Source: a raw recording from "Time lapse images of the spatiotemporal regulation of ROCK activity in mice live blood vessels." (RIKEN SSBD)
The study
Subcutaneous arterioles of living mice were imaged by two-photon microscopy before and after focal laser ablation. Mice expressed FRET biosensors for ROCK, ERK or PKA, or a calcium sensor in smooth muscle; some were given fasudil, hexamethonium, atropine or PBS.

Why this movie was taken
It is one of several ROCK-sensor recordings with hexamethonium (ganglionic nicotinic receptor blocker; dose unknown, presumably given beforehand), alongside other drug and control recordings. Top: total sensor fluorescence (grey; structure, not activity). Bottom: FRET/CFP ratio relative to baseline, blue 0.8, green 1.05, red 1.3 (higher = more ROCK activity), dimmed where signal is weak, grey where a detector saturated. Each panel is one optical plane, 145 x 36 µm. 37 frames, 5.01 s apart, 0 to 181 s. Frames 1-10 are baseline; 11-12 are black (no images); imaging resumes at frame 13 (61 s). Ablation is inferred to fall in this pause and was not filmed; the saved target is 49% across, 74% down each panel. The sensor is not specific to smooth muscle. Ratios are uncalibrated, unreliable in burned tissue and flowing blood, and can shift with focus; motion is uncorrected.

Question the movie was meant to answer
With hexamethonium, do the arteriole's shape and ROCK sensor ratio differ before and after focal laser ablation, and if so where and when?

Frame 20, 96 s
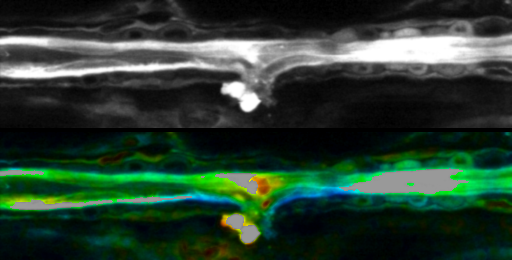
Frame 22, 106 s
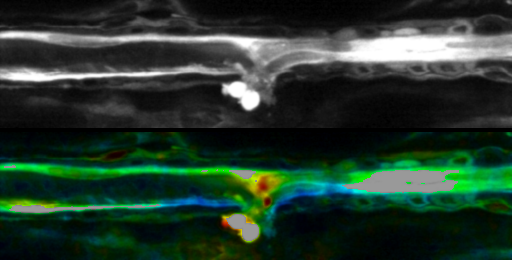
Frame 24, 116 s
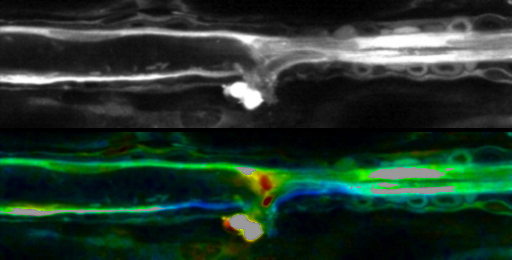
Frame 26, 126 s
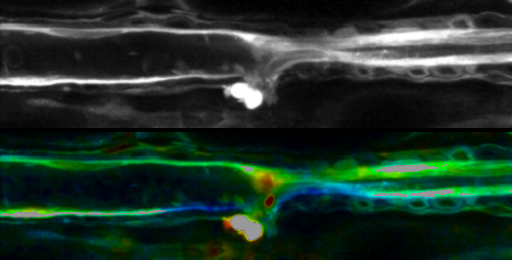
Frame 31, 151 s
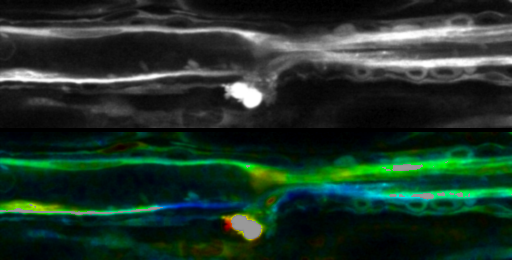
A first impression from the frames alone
The two sides reopen about 25 s apart, each from the far end toward the wound, and the downstream lumen opens before any through-flow is visible. Seen: the probable upstream lumen opens by 96 s, tapering toward the wound. The other side loosens from about 116 s, also widest away from the wound. Its lumen is about 3 µm by 126 s, while streaks return only from about 156-161 s. Inference: upstream pressure could explain the first side, but the second must fill from beyond the field, through an unresolved channel or from a collateral. Opening far-to-near on both sides also fits a constrictor signal centred on the wound that decays with time and distance. The two explanations make different predictions.

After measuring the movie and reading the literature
Injured arteriole's second half refills from its far end
In one small artery pinched shut after a laser wound, the two halves reopened 15-25 seconds apart, and two cells in the later half drifted toward the wound and then partly back before fast flow returned, suggesting that this half first refilled from its far end.

The tests that would settle this, volume imaging and a plasma dye through the neck, cannot be run on one optical plane. What follows is one vessel and two tracked features.

When laser wounding shuts a small artery, each side of the pinch can lose its blood separately and must regain it separately. The first reader saw the two sides reopen about 25 s apart, the later one before visible flow. The timing holds: the left core darkens at 96 s and the right at 121 s, while wall-to-wall width gives about 22 s at onset and 15 s at half recovery. The proposed progression toward the wound is only partly there. Within about 30 µm of the neck the core darkens later, but width recovers almost simultaneously along most of each segment.

The addition concerns how the later segment filled. Two features in the right lumen move together 8-10 µm toward the wound by frame 28, pause, and move 4-5 µm back by frame 31, with nearly constant spacing. A dot stuck beside them stays still and tissue drift is within a pixel. The inward phase coincides with the main widening, so filling from the far end is likely. At 156 s a dark track is seen in the neck with cells beyond it, and streaks follow on both sides at 161 s.

I do not claim a proven sealed sac. A volume-conserving model puts 7 of 14 positions within 7 px if area follows width and 1 of 14 if it follows width squared; three predictions fall outside the field under the better version. Cells barely move as the lumen first narrows, and left cells move inward more than widening explains, so blood may have leaked at the wound. The upstream side could not be read from streaks.

Processing matters. Smoothing, display gamma, wall saturation and a single plane can alter widths and thresholds, and an axial shift was not testable. They do not readily make two features reverse beside a static dot, but frames 5 s apart leave cell identity an assumption.

No general rule emerges. One side clearly leads in 3 of 6 movies including this one; PBS and one hexamethonium vessel are near-synchronous or mixed, and another hexamethonium vessel opens from the wound outward on its right. The drift is established in 1 of 6. No drug effect can be claimed.

Reversed supply beyond a blocked arteriole is known in brain, as is threshold reopening. The brief inward and outward movement in a reopening wounded segment was not found in print, but the source paper could not be located.

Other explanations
1. Intrinsic difference in contraction or injury between sides sets the delay (about 0.3). Not excluded; tone was not measured.
2. Blood leaving through the wound or neck draws cells inward from both ends (about 0.2). For: excess inward motion on the left. Against: outward motion on both sides after frame 29. It would still mean far-end filling on the right, but not a sealed sac.
3. Constrictor signal centred on the wound, fading with distance (about 0.15 for the side delay). For: core darkness is last within 30 µm of the neck; neck last in main and PBS. Against: the sides differ by 15-25 s; hex8c right opens in reverse.
4. The right side fills through an out-of-plane neck channel (about 0.12). Against: cells move toward the wound during the large widening. A small leak is not excluded.
5. Focus or stage shift (about 0.05). In-plane drift is too small; axial shift was not measurable.
6. Saturation or threshold artefact (about 0.05). Width onset gives a similar delay.
7. Different cells in successive frames mistaken for the same ones (about 0.08). Against: paired motion and nearly constant spacing.
8. Right lumen always open outside this plane: untested.

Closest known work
Nearest: PMC7067739 (opened): after middle cerebral artery ligation in rats, flow in downstream pial arteriole segments reverses through collaterals. Same: the segment beyond a block is supplied from its far end. Differs: brain, permanent ligation, sustained flow. Left as new: brief inward and outward cell movement in a collapsed, reopening skin arteriole segment before through-flow.
PMC12941644 (opened): review of critical closing pressure; arterioles collapse with tone, reopen above a threshold, beds reopen in sequence. Whole-bed theory, not two sides of one wound.
PMC6169741 (opened): spread of constriction in isolated rat mesenteric arteries; non-regenerative calcium signals decay with distance. No wound or reopening.
PMC11406265 (opened): laser injury of brain capillaries causes upstream constriction over days to weeks.
PMC3197572 (opened): laser rupture of penetrating arterioles; my word search found no relevant passage.
PMC7383902 (opened): biosensor review; searched passages not relevant.

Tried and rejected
Flow direction from streak slopes: near zero or mixed on the left, no valid value on the right because the window was too small; 'upstream' is unassigned. First lumen-width measure: contaminated by perivascular cells and wall stripes. Outer width: jumps where neighbouring structures interfere, including one left group of the main movie after frame 28, so other movies are compared by core/wall timing. Generic peak detection at 3 SD found the moving feature only in frames 27-28; positions were read by eye and checked by contrast afterwards. Blind-sac model as a quantitative test: 7 of 14 positions with width, 1 of 14 with width squared, so kept only as an idea about direction.

